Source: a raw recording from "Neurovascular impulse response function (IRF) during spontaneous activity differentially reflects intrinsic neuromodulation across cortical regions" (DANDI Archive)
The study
The authors use widefield imaging of dorsal cortex in awake, head-fixed mice to ask whether the coupling between spontaneous neuronal activity and haemodynamics depends on neuromodulation. Pupil, whisking and body movement track arousal.

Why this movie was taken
It is one of many resting-state recordings, not chosen for what it shows, and may be uneventful. Male Thy1-jRGECO1a mouse, no stimulus, windows over both hemispheres, anterior up (the picture may be rotated or mirrored). Left: population neuronal calcium (jRGECO1a). Middle: acetylcholine (GRAB-ACh). Right: total haemoglobin from reflectance (blood volume). Each pixel is shown as change from its clip median, brighter is more; black is outside the exposed cortex. The 54 s excerpt has 181 frames, 0.3 s apart; in the middle and right panels every other frame is interpolated. Fluorescence was corrected for haemoglobin absorption, but vessel artefacts can remain. Motion and bleaching were not corrected by the clip makers. Single cells are not resolved; scale not recorded. Recorded 2 s means: pupil 12-15% of eye diameter until 44 s, 19% at 44-46 s, then 16-17%; whisking highest at 44-46 s; body movement highest at 2-4 s.

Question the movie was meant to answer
How do calcium, acetylcholine and blood volume vary over time and across the cortex at rest, and how do they relate to each other and to arousal?

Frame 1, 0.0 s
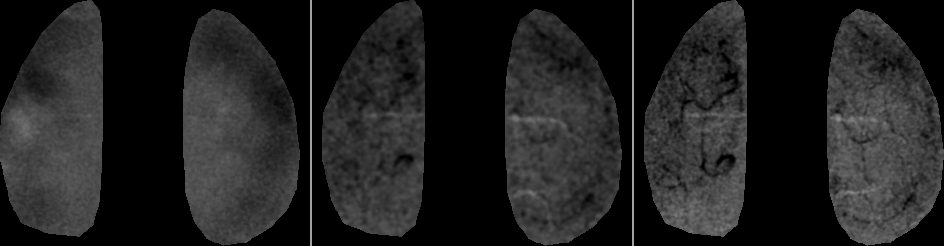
The dorsal cortex of an awake mouse is filmed through windows over both hemispheres, reporting three linked processes. Thy1-expressing excitatory neurons carry jRGECO1a, so their summed calcium signal follows population spiking and synaptic drive. GRAB-ACh reports acetylcholine, released mainly by basal forebrain axons and known from other work to rise with arousal, whisking and movement. Total haemoglobin reports blood volume, which normally increases about a second or more after local activity as arterioles dilate, though neuromodulators can also act on vessels. The recording asks whether that neurovascular link holds constant as arousal drifts without a stimulus.

At this moment the cortex shows no widespread activation. Calcium is fairly even, except for a small active patch in lateral cortex of one hemisphere, possibly somatosensory, bordered anteriorly by a quieter zone; the other hemisphere is quieter along its anterolateral margin and shows no clear matching patch. Acetylcholine is low and diffuse, slightly lower anteriorly, consistent with the small pupil. Blood volume is also lower anteriorly, especially along branching pial vessels, with no clear local rise over the active patch. Some vessel outlines recur in the GRAB-ACh signal, so those lines probably reflect residual haemoglobin absorption or brain motion rather than acetylcholine release.

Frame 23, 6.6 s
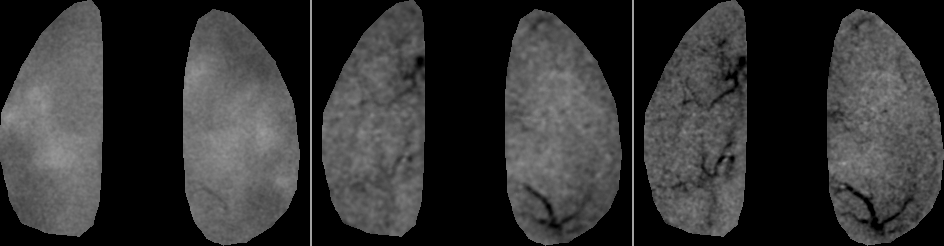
Cortical excitatory neurons swing between synchronized quiet and active phases, and end the interval in a broad bilateral burst. jRGECO1a calcium falls deeply in lateral and posterior cortex of both hemispheres at 0.9-1.2 s and rebounds in anterolateral and lateral patches by 2.1 s. Lateral cortex of one hemisphere quiets strongly again at 3.0-3.3 s beside a firing anterolateral focus. At 5.4 s central, medial and posterior cortex ignite on both sides within one 0.3 s step, by about 5%, and calcium stays mostly raised to 6.6 s. Callosal and shared thalamic input could explain the bilateral match; drowsiness is plausible with so small a pupil, but the cycling alone does not show it.

GRAB-ACh dips early, climbs little until 4.8 s except in that anterolateral cortex, then rises sharply between 5.4 and 6.6 s. This follows the broad burst and growing whisking better than the 2-4 s movement peak. Basal forebrain axons probably released more transmitter, with the pupil drifting only from 13 to 15%.

Blood volume stays low overall but rises by about 0.9 uM in the same anterolateral cortex by 3.6 s, roughly 1.5 s after its burst began: a plausible local vascular response, though GRAB-ACh copies it. Posterior vessels darken in both signals from 5.4 s, which favours brain motion or haemoglobin residue over constriction.

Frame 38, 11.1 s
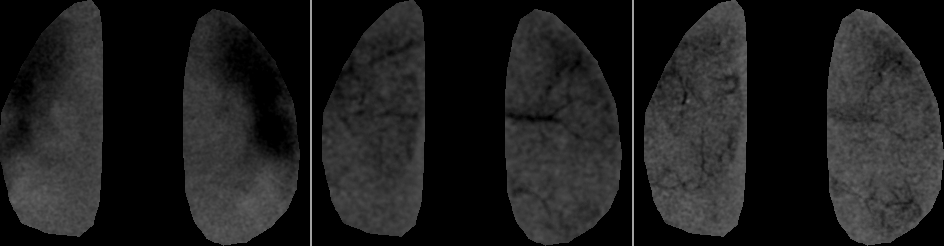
Excitatory neurons fire a second broad bilateral burst as acetylcholine peaks, then cycle down into a deep regional quiet phase. At 6.9-7.5 s jRGECO1a is raised across almost all exposed cortex, by 4-5% centrally and medially, and by 8.1 s activity is confined to matching lateral patches. Anterior and anterolateral cortex fall quiet at 8.4 s, and a third, weaker central-medial burst follows at 8.7-9.0 s. Anterolateral neurons quiet again while lateral patches stay active at 10.2 s; by 11.1 s those patches have fallen silent too, sparing medial and posterior cortex. This mirrored pattern strengthens the case for callosal or shared thalamic coordination. The troughs probably reflect synchronized loss of firing.

GRAB-ACh peaks at 7.2-7.8 s, during the strongest whisking so far, then falls from 8.4 s, first anteriorly, with a small rebound at 9.6 s. Basal forebrain release thus accompanies the large burst, and the deepest quiet comes as it wanes, but one episode cannot show cause.

Blood volume is raised centrally by 7.8 s while anterior cortex stays low, which fits a weak, delayed response to the bursts since 5.4 s; it drops everywhere by 8.4 s. Posterior vessel darkening is largely gone by 8.1 s, favouring brain motion over constriction.

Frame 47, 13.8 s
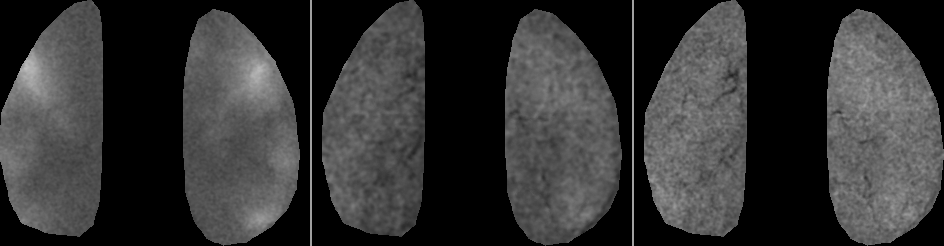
Excitatory neurons leave the lateral quiet phase piecemeal, and the two hemispheres recover out of step before realigning. By 11.4 s, jRGECO1a has largely recovered in anterior cortex of one hemisphere, while the other stays silent anterolaterally. The silent zones shrink by 12.0 s. At 12.6 s the anterolateral margins are quiet on both sides, but only the slower hemisphere fires a moderate lateral burst, which is gone within about 0.6 s. Posterolateral cortex becomes active on both sides at 13.2-13.5 s, and by 13.8 s matching anterolateral patches are active together. Local recurrent circuits probably help set when each region re-enters its active state, so callosal or shared thalamic input coordinates the hemispheres only intermittently.

GRAB-ACh stays low until about 12.6 s, then rises diffusely by about 2% as calcium recovers, while the pupil remains small. Parenchymal blood volume rises broadly between 13.2 and 13.8 s without copying the calcium patches. This could be a response to recovering activity or a cholinergic vascular effect, but residual haemoglobin signal could also link the two, since they rise almost together. Medial vessels darken briefly in both signals around 12-13 s, again favouring motion.

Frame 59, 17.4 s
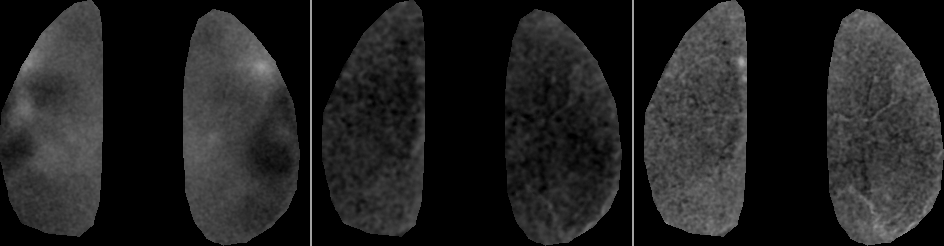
Excitatory neurons now alternate between a lateral strip and medial cortex, one territory firing while the other falls silent. At 14.4 s, jRGECO1a surges in anterolateral cortex of both hemispheres, and along the lateral margin of only one, as central and medial neurons fall deeply quiet on both sides. By 15.0 s that lateral strip has itself gone silent, and by 15.6 s medial cortex has recovered. The pattern returns at 16.8 s and at 17.1 s is as deep as before, most of all in central and posterior cortex of the same hemisphere. It reverses by 17.4 s, leaving lateral cortex quiet on both sides beside a persisting anterolateral focus. Bursts probably end through adaptation and synaptic depression, while thalamic or long-range cortical input may set which network fires next.

GRAB-ACh falls diffusely after about 15 s, briefly recovers near 16.8 s, and is lowest at 17.4 s, suggesting less basal forebrain release while the pupil stays small. Parenchymal blood volume slips modestly from its 13.8-14.4 s level without a clear copy of the calcium alternation. Vessel lines brighten in GRAB-ACh and haemoglobin at 14.4 s and show faintly in calcium, favouring motion over dilation.

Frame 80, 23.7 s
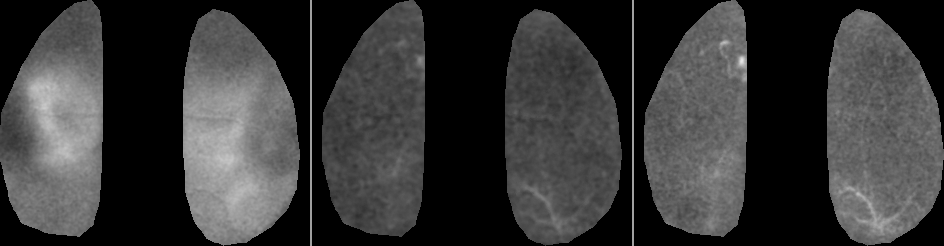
Excitatory neurons return from local lateral cycling to broad activation of central and medial cortex in both hemispheres. Anterior cortex is deeply quiet on both sides at 18.0 s and mildly active by 18.6 s. At 19.2 s lateral patches fire on both sides; by 19.5 s an anterolateral band is silent bilaterally and those patches are barely above rest. After a dim, nearly uniform pause at 20.4 s, central patches activate bilaterally at 21.6-21.9 s and subside by 22.2 s. They return at 23.7 s in a burst about twice as large, sparing anterior cortex and much of the lateral margin. Recovery from adaptation may have primed this second burst, with callosal or thalamic drive synchronizing it.

GRAB-ACh recovers from its 17.4 s trough, dips at 20.4 and 22.2 s, and lies near its clip median when the large burst begins. Strong synchrony therefore does not require the lowest acetylcholine.

Parenchymal blood volume shows no matching central rise after 21.6 s, and it is too early to judge the 23.7 s burst. Posterior vessels stay raised; dilation is possible, but their GRAB-ACh copy suggests haemoglobin residue or motion.

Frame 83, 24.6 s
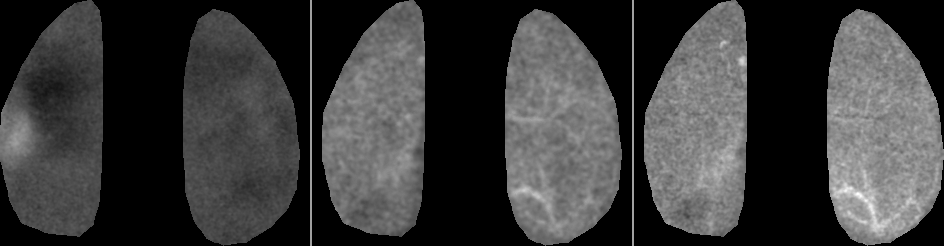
Excitatory neurons end the bilateral central-medial burst almost together, and lateral cortex of one hemisphere then fires as its central neighbours fall silent. jRGECO1a drops by half by 24.0 s and is nearly even by 24.3 s, when a patch ignites at the lateral edge on one side and weaker anterolateral activity appears on the other. By 24.6 s that patch reaches further inward beside a deep anterolateral trough, while the opposite hemisphere is broadly quiet. Adaptation or synaptic depression probably helps end the burst; recruitment of the lateral network appears local.

GRAB-ACh is close to its clip median at 23.7-24.0 s, then rises diffusely by about 2% by 24.6 s. The cholinergic signal thus follows the burst rather than leading it.

Parenchymal blood volume also rises broadly, by about 1.5 uM between 23.4 and 24.6 s, the largest rise so far. A delay of just under a second fits a vascular response to the burst, but the rise includes anterior cortex that the burst spared, and vessels brighten in GRAB-ACh at the same moment, so shared haemoglobin residue, motion or a cholinergic vascular effect may contribute.

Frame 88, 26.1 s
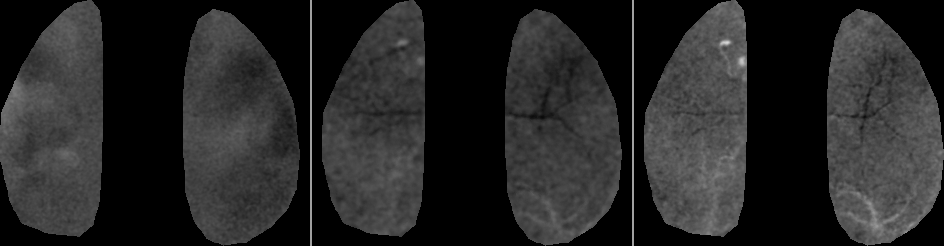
Excitatory neurons in lateral cortex fire out of step, then together, as the two hemispheres briefly realign. jRGECO1a fades from the first side's lateral patch by 24.9 s while a weaker patch appears opposite, clearer at 25.2 s. The first side fires again at 25.5 s, and by 25.8 s both lateral margins are active, more strongly in the second hemisphere, beside quiet anterolateral zones. By 26.1 s both bursts have largely ended, leaving cortex near or below rest. Callosal or shared thalamic drive may have synchronized networks that otherwise cycle locally.

GRAB-ACh falls diffusely after its 24.6 s peak and is back near its clip median by 25.8 s, suggesting waning basal forebrain release, although the fall in haemoglobin may contribute.

Parenchymal blood volume also falls broadly and is back near baseline by 25.8 s, about two seconds after the 23.7 s burst. If its brief rise was a response to that burst, it ended quickly; withdrawal of cholinergic dilation is another possibility. Central vessels darken in both signals after showing paired bright and dark edges at 25.2 s, which favours motion there over pure constriction.

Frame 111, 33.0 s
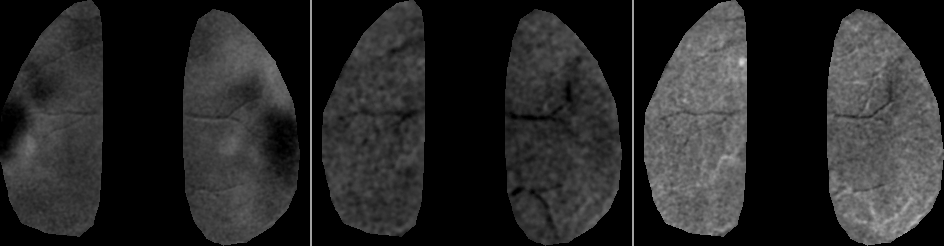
Excitatory neurons pass through alternating one-sided, central and anterolateral bursts to a broad bilateral activation, then into matching lateral silence. jRGECO1a surges in lateral and anterolateral cortex of one hemisphere at 27.3 s. A moderate central burst follows on both sides at 27.6 s, and anterolateral foci at 28.2 s. Anterolateral cortex is deeply silent on both sides by 29.1 s, and one step later, at 29.4 s, central, medial and posterior cortex fire together. This largely subsides by 30.6 s, leaving lateral patches. At 33.0 s lateral neurons are deeply silent bilaterally, with small central foci still active. Shared thalamic or callosal input probably synchronizes these phases, and adaptation may deepen the silence.

GRAB-ACh rises diffusely from 28.2 to 28.8 s, is held to 30.6 s, then falls by 31.8 s and stays low. It was therefore already raised before this large burst.

Parenchymal blood volume dips at 29.4 s, rises by 30.0-30.6 s, most in central and posterior cortex, falls by 31.8 s and recovers by 33.0 s. The first rise comes about a second after the burst and is the likelier response to it; the later one is too late and lacks its outline. GRAB-ACh and haemoglobin diverge at 29.4 and 33.0 s, so haemoglobin leakage cannot be the whole of their usual match; vessel edges in all three signals at 33.0 s indicate motion.

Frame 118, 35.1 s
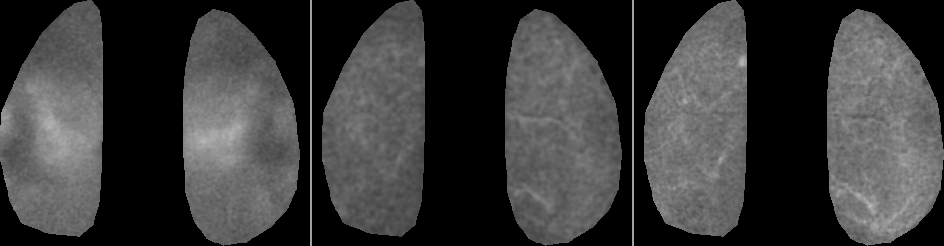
Excitatory neurons break out of lateral silence in uneven local bursts, then recruit central and medial cortex of both hemispheres together. By 33.3 s jRGECO1a rises in lateral cortex strongly on one side and weakly on the other; at 33.6 s the second side fires along its lateral margin while the first has faded, and at 33.9 s paired foci appear further back. The second side then falls deeply quiet across anterior and lateral cortex by 34.2 s, and its anterolateral neurons rebound by 34.5 s while the margin stays silent. After a near-even pause at 34.8 s, matching central patches burst at 35.1 s, sparing anterior and much of lateral cortex. Shared thalamic or callosal input probably synchronizes this network, while local adaptation may shape the lateral cycles.

GRAB-ACh returns to its clip median by 33.6 s and gains about 1% more by 34.8 s, just before the burst. Whisking and body movement are also raised in the 34-36 s bin, so a brief arousal may have recruited basal forebrain axons although the pupil stayed small.

Parenchymal blood volume is moderately raised and nearly steady through 35.1 s. Any response to the new burst would come later.

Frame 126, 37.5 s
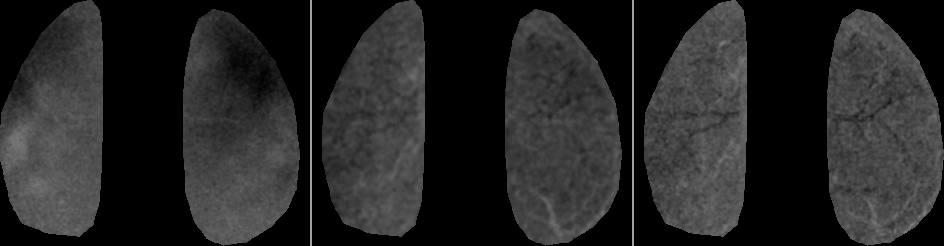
Excitatory neurons fire a second central-medial burst, shift activity outward to lateral cortex, and then fall silent anteriorly. jRGECO1a eases centrally at 35.4 s, leaving an anterolateral extension, then surges on both sides to 36.0 s, more strongly and broadly in one hemisphere. By 36.3 s central activity has roughly halved on that side while anterolateral and lateral foci fire in both hemispheres; these weaken by 36.6 s. At 37.2 s one hemisphere keeps a lateral patch and the other a more central one, and by 37.5 s anterior silence is bilateral but deeper in the first. Shared callosal or thalamic input probably aligns the handover, while adaptation may help end each burst.

GRAB-ACh peaks diffusely at about 36.6 s, half a second after the calcium peak, then falls sharply by 37.2-37.5 s. Whisking and body movement rise at 34-36 s and the pupil goes only from 12 to 14%, so a brief cholinergic pulse with a small arousal is plausible.

Parenchymal blood volume stays slightly raised through 36.6 s and falls by 37.2-37.5 s, so it shows no sustained response to the two bursts. Central vessels are bright in GRAB-ACh but not in haemoglobin at 36.0-36.6 s, then dark in both, so incomplete absorption correction and motion limit any claim of constriction.

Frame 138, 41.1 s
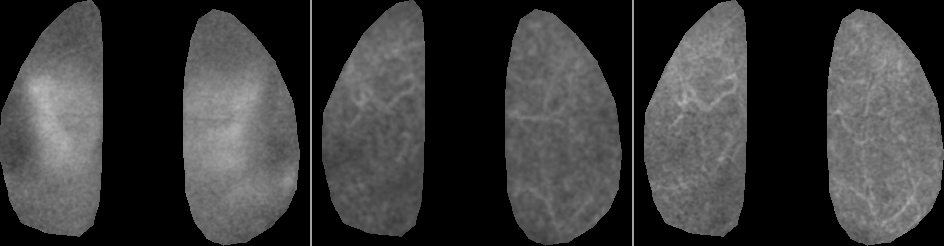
Excitatory neurons move through a rapid sequence, matched in place across hemispheres but not in strength, that ends in another central-medial burst. By 38.1 s the silence in jRGECO1a has spread from anterior to lateral cortex. Lateral neurons rebound by 38.7 s with matching anterior foci, then fall silent again with anterior cortex at 39.0 s. An anterolateral burst follows at 39.3 s, much larger in one hemisphere, beside deep lateral silence. It gives way at 39.6 s to quiet across almost the whole cortex, which persists laterally at 39.9 s and reaches posterior cortex in one hemisphere. Small foci reappear by 40.5 s before central-medial cells fire together at 41.1 s. Shared callosal or thalamic drive probably aligns these steps, with adaptation ending each burst.

GRAB-ACh is lowest around 38.4-39.0 s, then rises to 41.1 s, first in anterolateral cortex.

Parenchymal blood volume also rises, and at 40.2-40.8 s is greatest in anterolateral cortex, about a second after its burst: a plausible local vascular response. GRAB-ACh brightens there too, so haemoglobin residue or cholinergic dilation remains possible. Central vessels switch from dark to bright in both signals at 41.1 s, again suggesting motion or haemoglobin residue.

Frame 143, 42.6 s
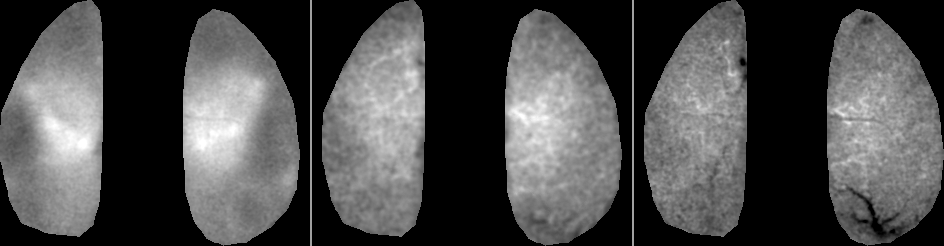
Excitatory neurons return briefly to rest, then launch a strong central-medial burst that, unlike the earlier ones, is held and growing rather than ended within about half a second. jRGECO1a drops to near resting level by 41.4 s, apart from a weak lateral patch in one hemisphere. At 41.7 s central activity returns together on both sides, with a posterolateral focus in that hemisphere, and by 42.0 s it has doubled to about 8%. The burst persists to 42.6 s, concentrated in a central-medial band; anterior and lateral cortex rise too, but far less. Shared thalamic or callosal drive probably sustains it.

GRAB-ACh climbs steadily from 41.4 s, becoming strong and broad, greatest centrally and medially. Basal forebrain release may be starting as whisking increases and before the pupil peak at 44-46 s, although overlap with the calcium burst leaves optical crosstalk possible.

Parenchymal blood volume dips at 42.0 s, then by 42.6 s rises above its earlier level in central cortex, more on one side. Under a second after the burst began, this may be the start of a local vascular response. Posterior vessels flip from bright to very dark within 0.6 s, favouring brain motion over constriction.

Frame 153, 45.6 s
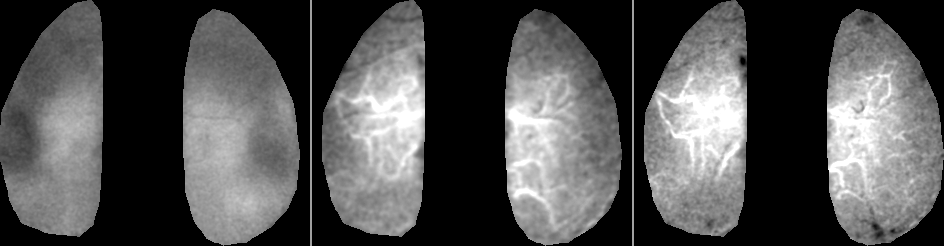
Excitatory neurons drive the central-medial burst to its strongest level of the clip, and a sustained rise in blood volume follows in the same territory. jRGECO1a builds from 42.6 s to a bilateral peak at 43.5-43.8 s, spreading further posteriorly in one hemisphere; the display reaches its ceiling there, so the true peak is higher. It falls by 44.7 s to a little over half that level and rebounds at 45.0-45.3 s, still above any earlier burst of the clip, while lateral cortex drops back towards rest on both sides, although whisking is at its highest.

Blood volume climbs along central branching pial vessels and in central parenchyma from about 42.6-43.2 s, roughly a second after the burst began, and is still rising at 45.0-45.6 s. This timing, location and persistence make it the clearest neurovascular response so far, probably arteriolar dilation. Arousal-related vascular drive could add to it, and motion still affects vessel edges.

GRAB-ACh stays high centrally as whisking and pupil peak, consistent with basal forebrain release. However, its vessel pattern increasingly copies haemoglobin, so residual absorption limits how much of this late signal is acetylcholine.

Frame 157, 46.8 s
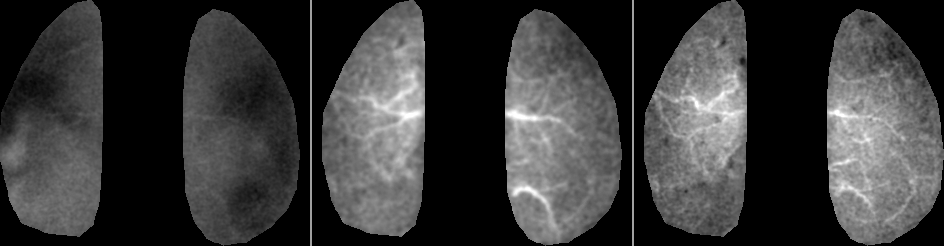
Excitatory neurons end the central-medial active phase and enter broad, bilateral quiet, and the blood-volume response recedes just behind them. jRGECO1a is still about 4% above rest centrally and medially in both hemispheres at 45.9 s, falls by more than half by 46.2 s, and then leaves mainly a lateral-edge patch on one side and a posterolateral focus on the other. It falls widely, and by 46.8 s anterolateral cortex is deeply silent on both sides. The posterolateral focus has given way to a trough within about 0.6 s, while only the opposite hemisphere keeps a lateral patch. Adaptation and loss of shared drive probably end the bilateral phase, leaving local circuits to set what persists.

Central blood volume holds its plateau until about 46.2 s, then nearly halves by 46.8 s. That decline begins almost three seconds after the calcium peak, but only about half a second after the active phase collapsed. This fits a transient neurovascular response that lasted as long as the activity, though waning arousal could contribute.

GRAB-ACh falls diffusely alongside it, consistent with less cholinergic release as pupil and whisking subside; its persistent vessel pattern means falling haemoglobin may account for part of the drop.

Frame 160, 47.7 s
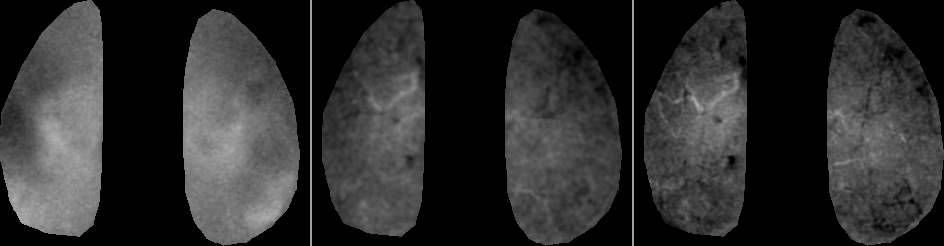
Excitatory neurons leave the broad quiet phase region by region, then re-enter a bilateral central-medial burst. By 47.1 s, jRGECO1a recovers in anterior cortex of one hemisphere as its lateral patch fades, while weak lateral activity appears opposite. By 47.4 s the first side's anterolateral neurons are deeply silent, and the second side's posterolateral trough has given way to a focus at the adjacent margin. Central-medial cells then fire together by 47.7 s, with posterolateral activity on both sides but lateral silence persisting in the first. Shared thalamic or callosal drive probably recruits the central network, while local adaptation sets lateral timing.

Blood volume keeps falling through 47.7 s, to below its clip median everywhere but centrally, and some pial branches turn dark on one side. Arterioles are probably returning to resting tone after the 43.5 s burst; the new burst is too recent to have a response.

GRAB-ACh falls diffusely to about its clip median, a little higher centrally, suggesting that basal forebrain release is waning, though falling haemoglobin may contribute. Central bursts thus recur without the strongly raised acetylcholine seen at 42-46 s.

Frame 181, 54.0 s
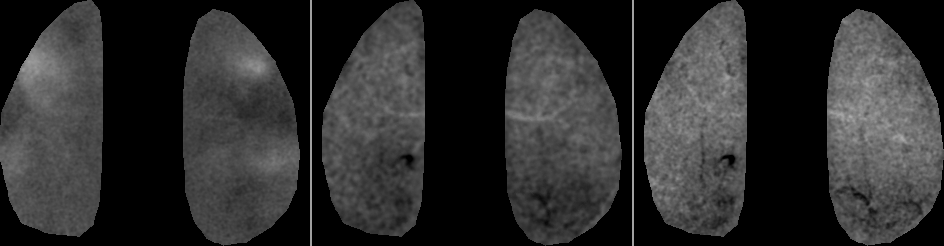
Excitatory neurons keep alternating between central-medial activity and local lateral bursts after the arousal episode, usually matched across hemispheres but unequal in strength. The central-medial burst holds to 48.0 s, and by 48.6 s jRGECO1a has left it for matching lateral patches. A stronger, more focal central phase builds from 49.8 s to 50.1 s and fades by 51.0 s. One hemisphere then develops deep anterolateral and posterior troughs by 51.3-51.6 s and fires in anterior and central-lateral cortex by 51.9 s, with only weak activity opposite. Activity broadens bilaterally at 52.8-53.1 s and contracts to paired anterolateral foci by 54.0 s. Shared callosal or thalamic drive probably aligns networks whose local adaptation still differs.

Blood volume peaks at 48.6, 51.0 and 53.4 s, each 0.3-0.9 s after a broad calcium phase and most clearly central in the first two, where it climbs by about 1.7 and 2.4 uM. Delayed arteriolar dilation after brief bursts is therefore likely for those two; the final rise is more diffuse and perhaps too quick.

GRAB-ACh rises and falls with blood volume, reaching its low at 52.8 s. Pulsed acetylcholine release could drive both, but this match and shared vessel outlines keep haemoglobin residue or motion possible.

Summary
Excitatory neurons in resting cortex fire in synchronized bursts, joined by callosal or thalamic input and probably ended by adaptation. Acetylcholine and blood volume follow over the next second or so. jRGECO1a calcium cycles within about a second between lateral or anterolateral bursts and deep silence, often mirrored across hemispheres but unequal in strength (14.4, 17.1, 39.3 s). Broad central-medial bursts recur throughout, at 5.4, 6.9-7.5, 8.7, 23.7, 29.4, 35.1, 36.0 and 41.1 s. GRAB-ACh rises with or just after many of them. From 41.7 s a central-medial burst is sustained for about four seconds, peaking at 43.5-43.8 s as acetylcholine rises; whisking is already high at 42-44 s and the pupil peaks at 44-46 s. Blood volume climbs in the same cortex from about 42.6-43.2 s, holds to 46.2 s and then falls with the end of the burst. Calcium is widely quiet by 46.8 s, and acetylcholine is back near its median by 47.7 s. Central bursts return at 47.7 and 50.1 s, and the clip ends with paired anterolateral foci.

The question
Largely, for timing. Calcium is fastest and most regional. GRAB-ACh is broader but not slow: its mean follows mean calcium by about 0.6 s (correlation about 0.7 before 42 s), and the same short lag appears in other recordings from this and other mice. Blood volume follows calcium region by region after 0.6-1.2 s. The link is weak before 42 s (correlation about 0.4 once shared fluctuations are removed, against 0.1 by chance), too weak to see in most single bursts, and strongest at 42-46 s. Across 2 s bins, calcium and GRAB-ACh track whisking better than pupil or body movement, as reported for cholinergic axons (PMC10238096). Bursts start at near-median (23.7 s) and raised (29.4, 35.1 s) acetylcholine, so acetylcholine does not simply set them. GRAB-ACh and haemoglobin move almost together and share vessel outlines, so absorption residue, motion or cholinergic dilation may link them. One arousal episode cannot show whether acetylcholine alters coupling.

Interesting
1. Central-medial bursts leave lateral cortex behind (35.1, 42.6 s), and a lateral strip can fire while medial cortex is silent (14.4, 17.1 s). Yet the two usually rise and fall together, so this looks like different gain on a shared drive plus occasional competition, not two opposed networks. Confidence is moderate. Atlas registration, longer recordings and thalamic silencing could test this.

2. Lateral bursts can be one-sided (24.6, 27.3 s), whereas central-medial bursts match closely between hemispheres (correlation 0.92 before 42 s, against about 0.7 laterally). Lateral networks may rely more on local circuits. Confidence is moderate, since the exposed windows differ. Silencing callosal axons should disrupt central matching more if the callosum provides it; persistent matching would favour shared thalamic input.

3. The largest blood-volume rise followed the sustained burst, but brief bursts at 47.7-48.0 and 50.1 s were followed by smaller central rises, while most before 42 s had little visible central response. Arterioles may integrate activity over seconds, or the arousal may have raised their gain afterwards. The pupil was about 14% of eye diameter here but about 54% in another run of this mouse, and head-fixed mice often doze when still (PMC7758068), so drowsiness or sleep cannot be excluded. Confidence is low with one event. EEG or muscle recording, and optogenetic bursts of varied length with and without cholinergic blockade, could separate these; a mutant GRAB-ACh that cannot bind acetylcholine would expose optical artefacts.

